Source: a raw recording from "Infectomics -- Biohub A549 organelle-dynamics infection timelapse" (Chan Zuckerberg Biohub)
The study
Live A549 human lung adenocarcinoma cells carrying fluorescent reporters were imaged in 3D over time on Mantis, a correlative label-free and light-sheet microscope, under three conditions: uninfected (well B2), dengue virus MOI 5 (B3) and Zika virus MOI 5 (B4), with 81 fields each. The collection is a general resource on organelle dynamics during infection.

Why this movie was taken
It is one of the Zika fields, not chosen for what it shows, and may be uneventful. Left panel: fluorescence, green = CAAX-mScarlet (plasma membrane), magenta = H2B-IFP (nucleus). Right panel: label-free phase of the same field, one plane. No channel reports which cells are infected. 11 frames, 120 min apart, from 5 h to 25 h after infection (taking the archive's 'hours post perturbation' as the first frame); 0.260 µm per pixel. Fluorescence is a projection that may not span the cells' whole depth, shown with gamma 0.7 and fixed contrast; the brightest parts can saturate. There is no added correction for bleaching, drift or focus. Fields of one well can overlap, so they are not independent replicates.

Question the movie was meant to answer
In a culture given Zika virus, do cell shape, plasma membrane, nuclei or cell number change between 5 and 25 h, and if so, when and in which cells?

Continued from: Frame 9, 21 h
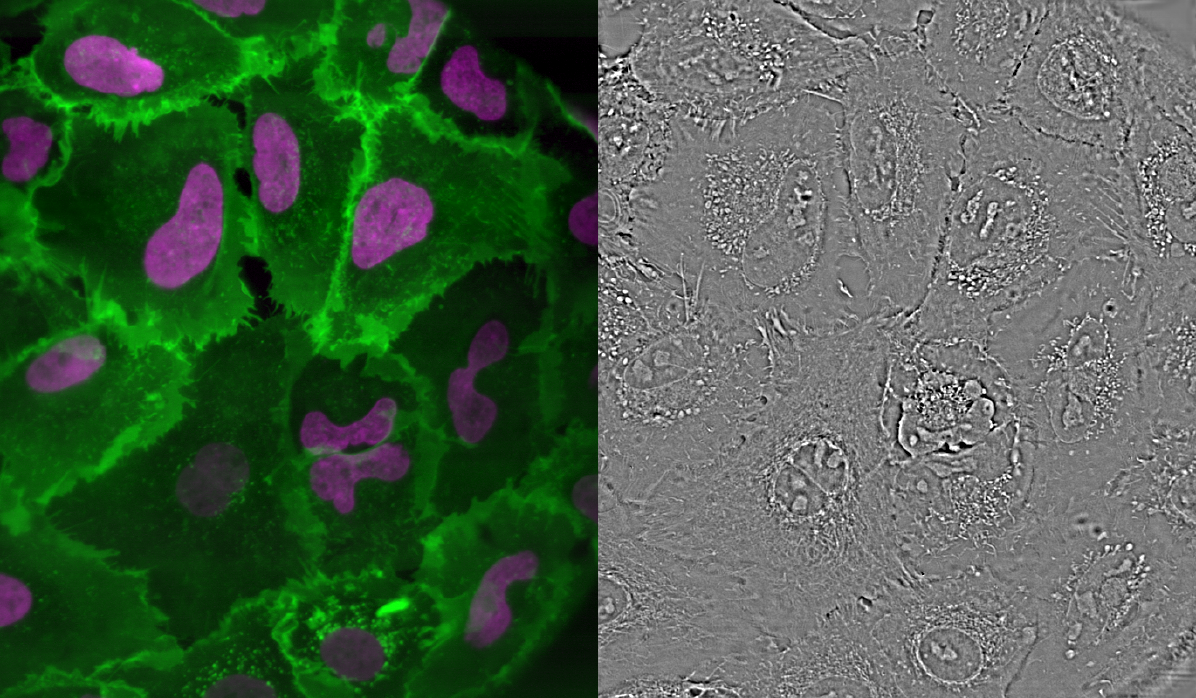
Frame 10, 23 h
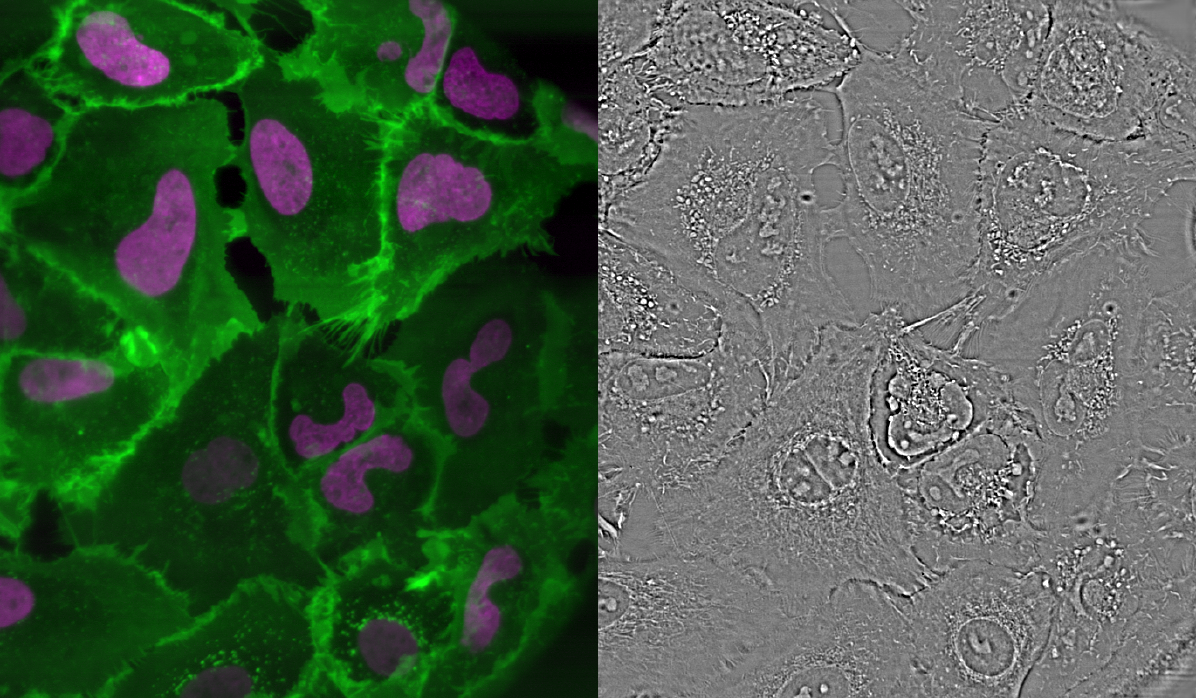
The left-hand pair is now held together by only a few narrow CAAX-positive bridges, as the slits between its cells have widened into gaps. Retraction is also under way next door: the central cell's nucleus has shifted up and away, and its lower corner has drawn back, leaving a fan of probable retraction fibres still anchored toward the daughters. Its border with the pair has narrowed again and carries fine spikes, so this contact fluctuates rather than maturing steadily. The upper-left cell has also lost its ruffled lower fringe and drawn in, with a high-contrast edge and granules massed beside its nucleus. Actomyosin pull against adhesions probably drives all three. At the right edge, a coarsely granular cell present at 21 h has left view, opening a gap.

The upper probable daughter's thickened centre persists for a second frame, its nucleus curled into a C around the granules. Its sister's nucleus has also curved into a C around an organelle-filled hollow, and phase-bright granules now line that cell's outer edge, an early sign of rounding there too. Organelle crowding, compression or a viral compartment all fit. Chromatin stays uncondensed in both, and I see no clear death or new division.

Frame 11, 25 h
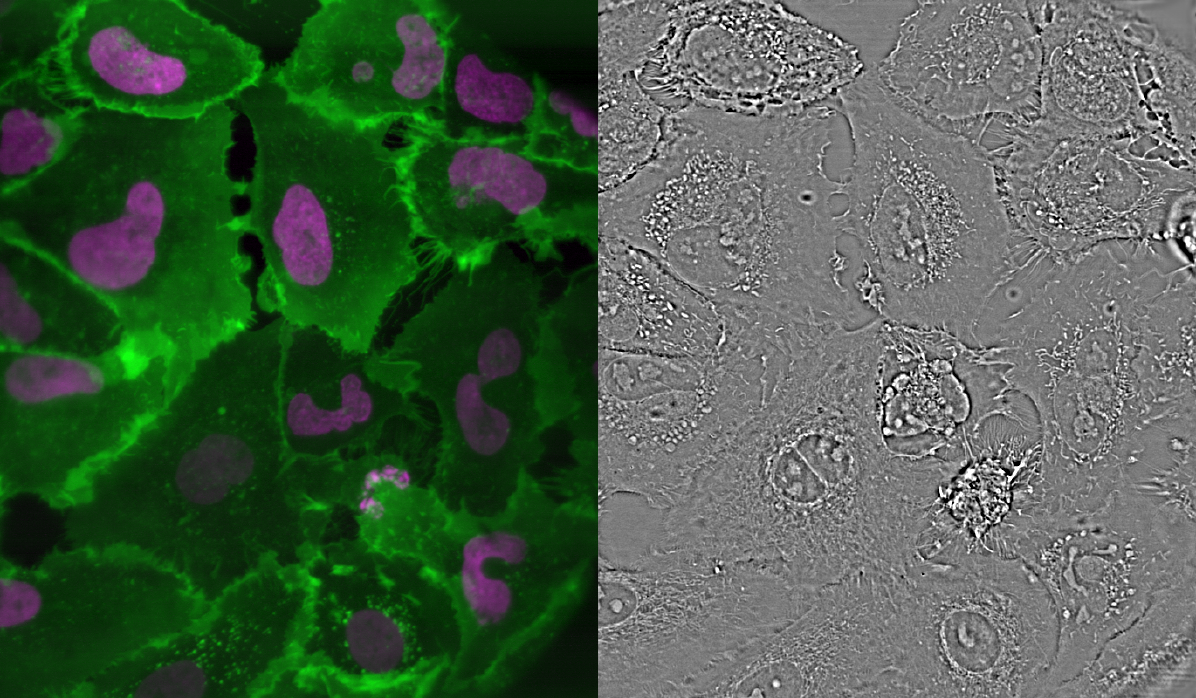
The lower probable daughter is dying, the first clear death I can trace here. At 23 h its chromatin was one smooth, curved nucleus of about 290 µm²; now H2B marks a cluster of bright, separate clumps covering about 110 µm², still roughly following that arc. The cell has shrunk into a dense, rough body in phase, leaving fine retraction fibres and a gap beside its sister. Clumps this separate, not gathered into a plate, favour apoptotic condensation and fragmentation over mitosis. Probably caspases are cutting chromatin and adhesions, but no reporter tests that.

The upper sister, thickened since 21 h, still has an intact, uncondensed, C-shaped nucleus around vacuole-like bodies. Zika injury is plausible, but one death without known infection status cannot show it.

Elsewhere, the central cell has retracted farther, trailing fibres, as the right-hand cell of the pair spreads into the vacated ground. The pair's lower gap has narrowed, so separation is not steadily progressing. The upper-left cell stays drawn in, with retraction fibres at one end. A rounded, refractile body now sits at the right edge, possibly a detaching or dying cell, but its nucleus is out of view. Most cells, including the binucleate one, remain spread, without general cytopathic change by 25 h.

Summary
These A549 cells balance actin-driven spreading against actomyosin pull and adhesion, so lamellae advance, contacts form and edges retract. From 5 to 15 h the cells crawled into open ground, which fell from about 6% of the field to under 1%; the central cell led this with a broad lamella. From 17 to 25 h some contacts loosened: the left-hand pair opened slits along its border (17–23 h), and the central cell withdrew, trailing retraction fibres (23–25 h). One cell very probably divided between 11 and 13 h, its two nuclei each holding about half the H2B. The presumed daughters respread by 15 h; the upper thickened around its nucleus from 21 h, and the lower shrank and its chromatin broke into clumps at 25 h, the only death I could trace. A compact pair with two small nuclei replaced one cell between 5 and 7 h, by division or arrival, and spread again by 9 h. Strongly bent or lobed nuclei became more common. In other work Zika replicates on ER near the nucleus, which no reporter here marks.

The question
Partly. Shape and plasma membrane changed throughout, mostly as reversible crawling, with small gaps reopening late (21–25 h). Uninfected fields closed over the same hours, so closure is not viral. Nuclei changed most: none of 11 separable outlines was clearly concave at 5 h, against 6 of 12 at 25 h, led by the daughters, the bent-nucleus cell to their right and the lower-right cell. In three uninfected fields nearly all nuclei stayed convex at 25 h; of two other Zika fields, one had several bent nuclei by 23 h and the other few. The bending is therefore suggestive, but uneven and from one well per condition. Cell number shows one very probable division (13 h), a possible earlier one (7 h) and one probable apoptosis (25 h); traffic across the edges prevents a net count. There was no general rounding, blebbing or loss by 25 h. Dying cells occurred in the uninfected well too, so one death cannot be attributed to Zika, and infection is unmarked.

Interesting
1. Nuclei increasingly curve around organelle clusters; one nucleus's notch grew from about 32 to 75 µm² between 15 and 25 h. In Zika-infected human cells a compartment around the centrosome makes nuclei bean-shaped, and was far commoner at 24 h than 12 h (PMC8699624); in infected A549 cells replication vesicles cluster on one side of the nucleus (PMC13288479). The change is clear, its cause uncertain. Score curvature blind across all fields of B2 and B4, then stain for viral envelope protein or double-stranded RNA, ER and centrosomes.

2. The probable sisters both became abnormal, one thickened with vacuole-like bodies and one dying about 12 h after division. They may share inherited infection or mitotic damage; Zika-linked vacuolation is known in other cells (PMC6971992). I am fairly sure of the death and of the kinship, not of the cause. Use faster imaging, a caspase reporter, a DNA-damage stain and a viral reporter, and compare sister fates between wells.

3. The binucleate cell neither divided nor died in 20 h. Its H2B outline became nearly one oval while phase kept a dividing line, so it may hold two appressed nuclei or one deeply folded nucleus. Similar dim paired nuclei occur in an uninfected field, so it need not be viral. It could be arrested after failed cytokinesis; confidence is low. Test with lamin staining in 3D, DNA content and a cell-cycle reporter.

